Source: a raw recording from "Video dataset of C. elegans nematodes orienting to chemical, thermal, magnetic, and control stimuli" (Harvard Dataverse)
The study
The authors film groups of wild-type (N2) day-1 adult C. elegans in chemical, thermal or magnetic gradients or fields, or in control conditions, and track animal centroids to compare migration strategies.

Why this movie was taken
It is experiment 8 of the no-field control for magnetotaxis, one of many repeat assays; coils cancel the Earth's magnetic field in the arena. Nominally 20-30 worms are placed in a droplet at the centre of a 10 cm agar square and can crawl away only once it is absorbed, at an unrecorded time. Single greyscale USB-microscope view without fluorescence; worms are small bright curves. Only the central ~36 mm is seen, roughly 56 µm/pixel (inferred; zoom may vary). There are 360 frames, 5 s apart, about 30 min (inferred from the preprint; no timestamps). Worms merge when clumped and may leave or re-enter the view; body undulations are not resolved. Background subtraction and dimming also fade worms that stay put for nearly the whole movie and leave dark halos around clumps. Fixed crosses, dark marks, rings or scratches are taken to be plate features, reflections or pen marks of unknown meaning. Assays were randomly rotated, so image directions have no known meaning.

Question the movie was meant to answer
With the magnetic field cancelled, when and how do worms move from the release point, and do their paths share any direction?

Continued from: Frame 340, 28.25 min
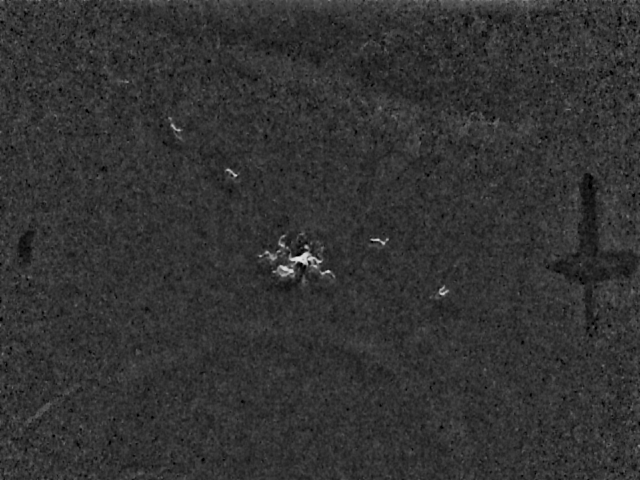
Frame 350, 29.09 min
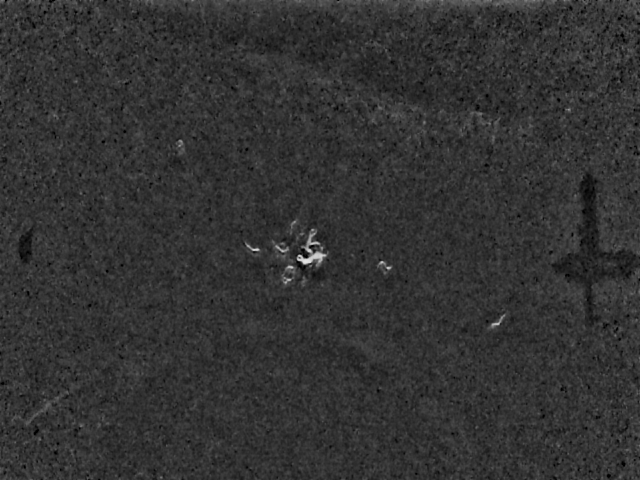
The core gains and loses animals at once, so after nearly 29 min its population is still exchanging more than dispersing. The worm that had run out to about 6 mm and stalled now heads straight back at nearly 0.2 mm/s and can no longer be seen apart by 28.84 min. Free crawling is thus clearly not the limit. Its reversed heading brought it back, and contact or residual moisture probably holds it.

Another animal leaves the near margin by 28.42 min, reaches about 4 mm, curls at 28.92 min and comes back more than 1 mm, as after a sharp reorientation turn. A third, barely clear, is reabsorbed by 28.67 min. By 29.09 min a looped body and a U-shaped one lie just beyond the core.

The worm that had hooked and curled then runs off at about 0.15 mm/s in a broad arc, ending 11 mm out. That supports the earlier reading of a turn, while its gradual curve suggests biased head bending. The remaining two gain little distance, and no shared heading appears.

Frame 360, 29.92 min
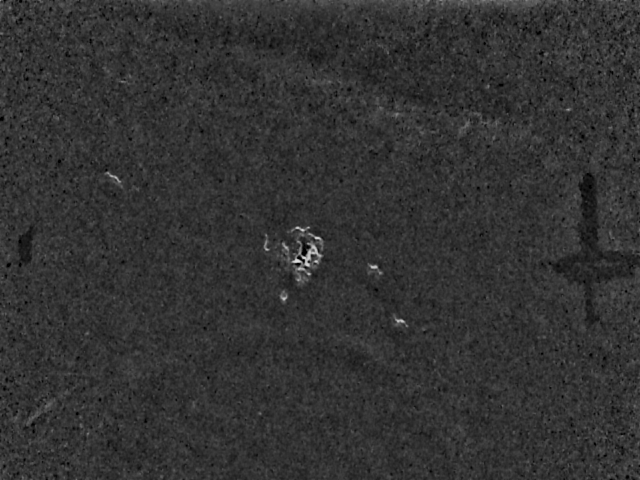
The core ends the recording looser in outline, but it has not emptied: it still covers about as much agar as at the start. Bodies fan out on most sides by 29.50 min, then by 29.92 min settle into a rounder mesh, with some lying along its rim. Residual moisture, contact or entanglement probably still limits how much their bending carries them outward. The looped body at the margin straightens, comes free by 29.50 min and reaches about 3 mm from the core's centre, then curls into a ring, probably a reorientation turn. The worm already on its way back, about 3 mm out at 29.09 min, links with the core; a separate animal on that side at the end may be the same one.

The farthest worm reverses its net course, coming about 5 mm inward at roughly 0.11 mm/s. Another heads inward, then turns at about 29.50 min and runs outward to nearly 12 mm. A third flexes almost in place.

After 30 min, departures have been staggered, often reversed and divergent. Local search plus trapping at the release point fits this, though attraction between worms is not excluded, and no shared heading is evident.

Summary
Day-1 adults crawl by passing alternating dorsoventral muscle bends along the body, and the thin water film that gives them grip can also trap them. At 0.00 min most visible worms were massed at the release point, with three outside. The core loosened around 5–7 min, but animals were back by 7.67 min, starting a cycle of release and recapture that lasted throughout. The worms in it kept bending, so they were active but held, probably by residual moisture, contact or entanglement. Free worms mostly crawled at 0.1–0.2 mm/s, interrupting runs with coils and turns, as expected of local search off food. Long trips occurred from the start: one worm was nearly 13 mm out at 3.00 min, and another looped to 14 mm at 11.00 min. They became more frequent after about 14 min: one worm reached 13 mm by 16.84 min and about 18 mm by 20.00 min, and two others about 13 mm by 19.09 and 19.50 min. After 24.92 min, several free worms made long curved runs, some inward. By 29.92 min the core was a rounder mesh that still covered about its starting area.

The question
This movie answers it partly. Departures were staggered, mostly single, and often reversed: worms left by 1.1 and 3 min, around 5–7 min, and repeatedly after 12.25 min. I saw no shared direction. Eight trips beyond 10 mm, some perhaps by the same animal, pointed to widely different sides (mean vector length 0.18, Rayleigh p about 0.8). Eight trips would usually reveal a strong bias but miss a weak one. Free worms lingered more on one half of the plate, but a few long-stayers dominate that count. Identities are uncertain and some worms left the view. When the droplet was absorbed remains unknown. In two other no-field runs the mass stayed compact, with almost no free worms, for about 7 and 13 min; this one began branched with worms outside, so absorption may have started before filming.

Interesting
First, free worms repeatedly returned and merged with the core, as at 7.67 and 28.84 min. Yet two free worms that touched at 12.58 min had parted by 13.00 min, so contact alone does not hold them. Turning may bring them within reach of a moist or tangled trap, or they may be attracted: indole ascarosides attract wild-type hermaphrodites (PMC3254649). I am confident of the returns, not the cause. Releasing worms singly, pre-drying the spot, or offering a worm-free wet patch would separate these; daf-22 mutants, which lack those ascarosides, would test chemical attraction.

Second, retention varies between controls. Over 30 min the mass emptied in one other no-field run (NOFIELD_4), shrank to a remnant in a second (NOFIELD_9) and persisted in a third (NOFIELD_7), as here. Drop volume or agar dryness could explain this, a guess; dyed buffer with varied drop volume would test it.

Third, long trips were more frequent after about 14 min, possibly a local-to-global search switch, reported at about 15 min off food (PMC4358340). My confidence is low: early worms also went 13–14 mm, later runs still curved or reversed, and only about half of tracked worms show such a switch (PMC12310198). Tracking isolated worms from the moment they leave food, with AVA calcium imaging, would test it.

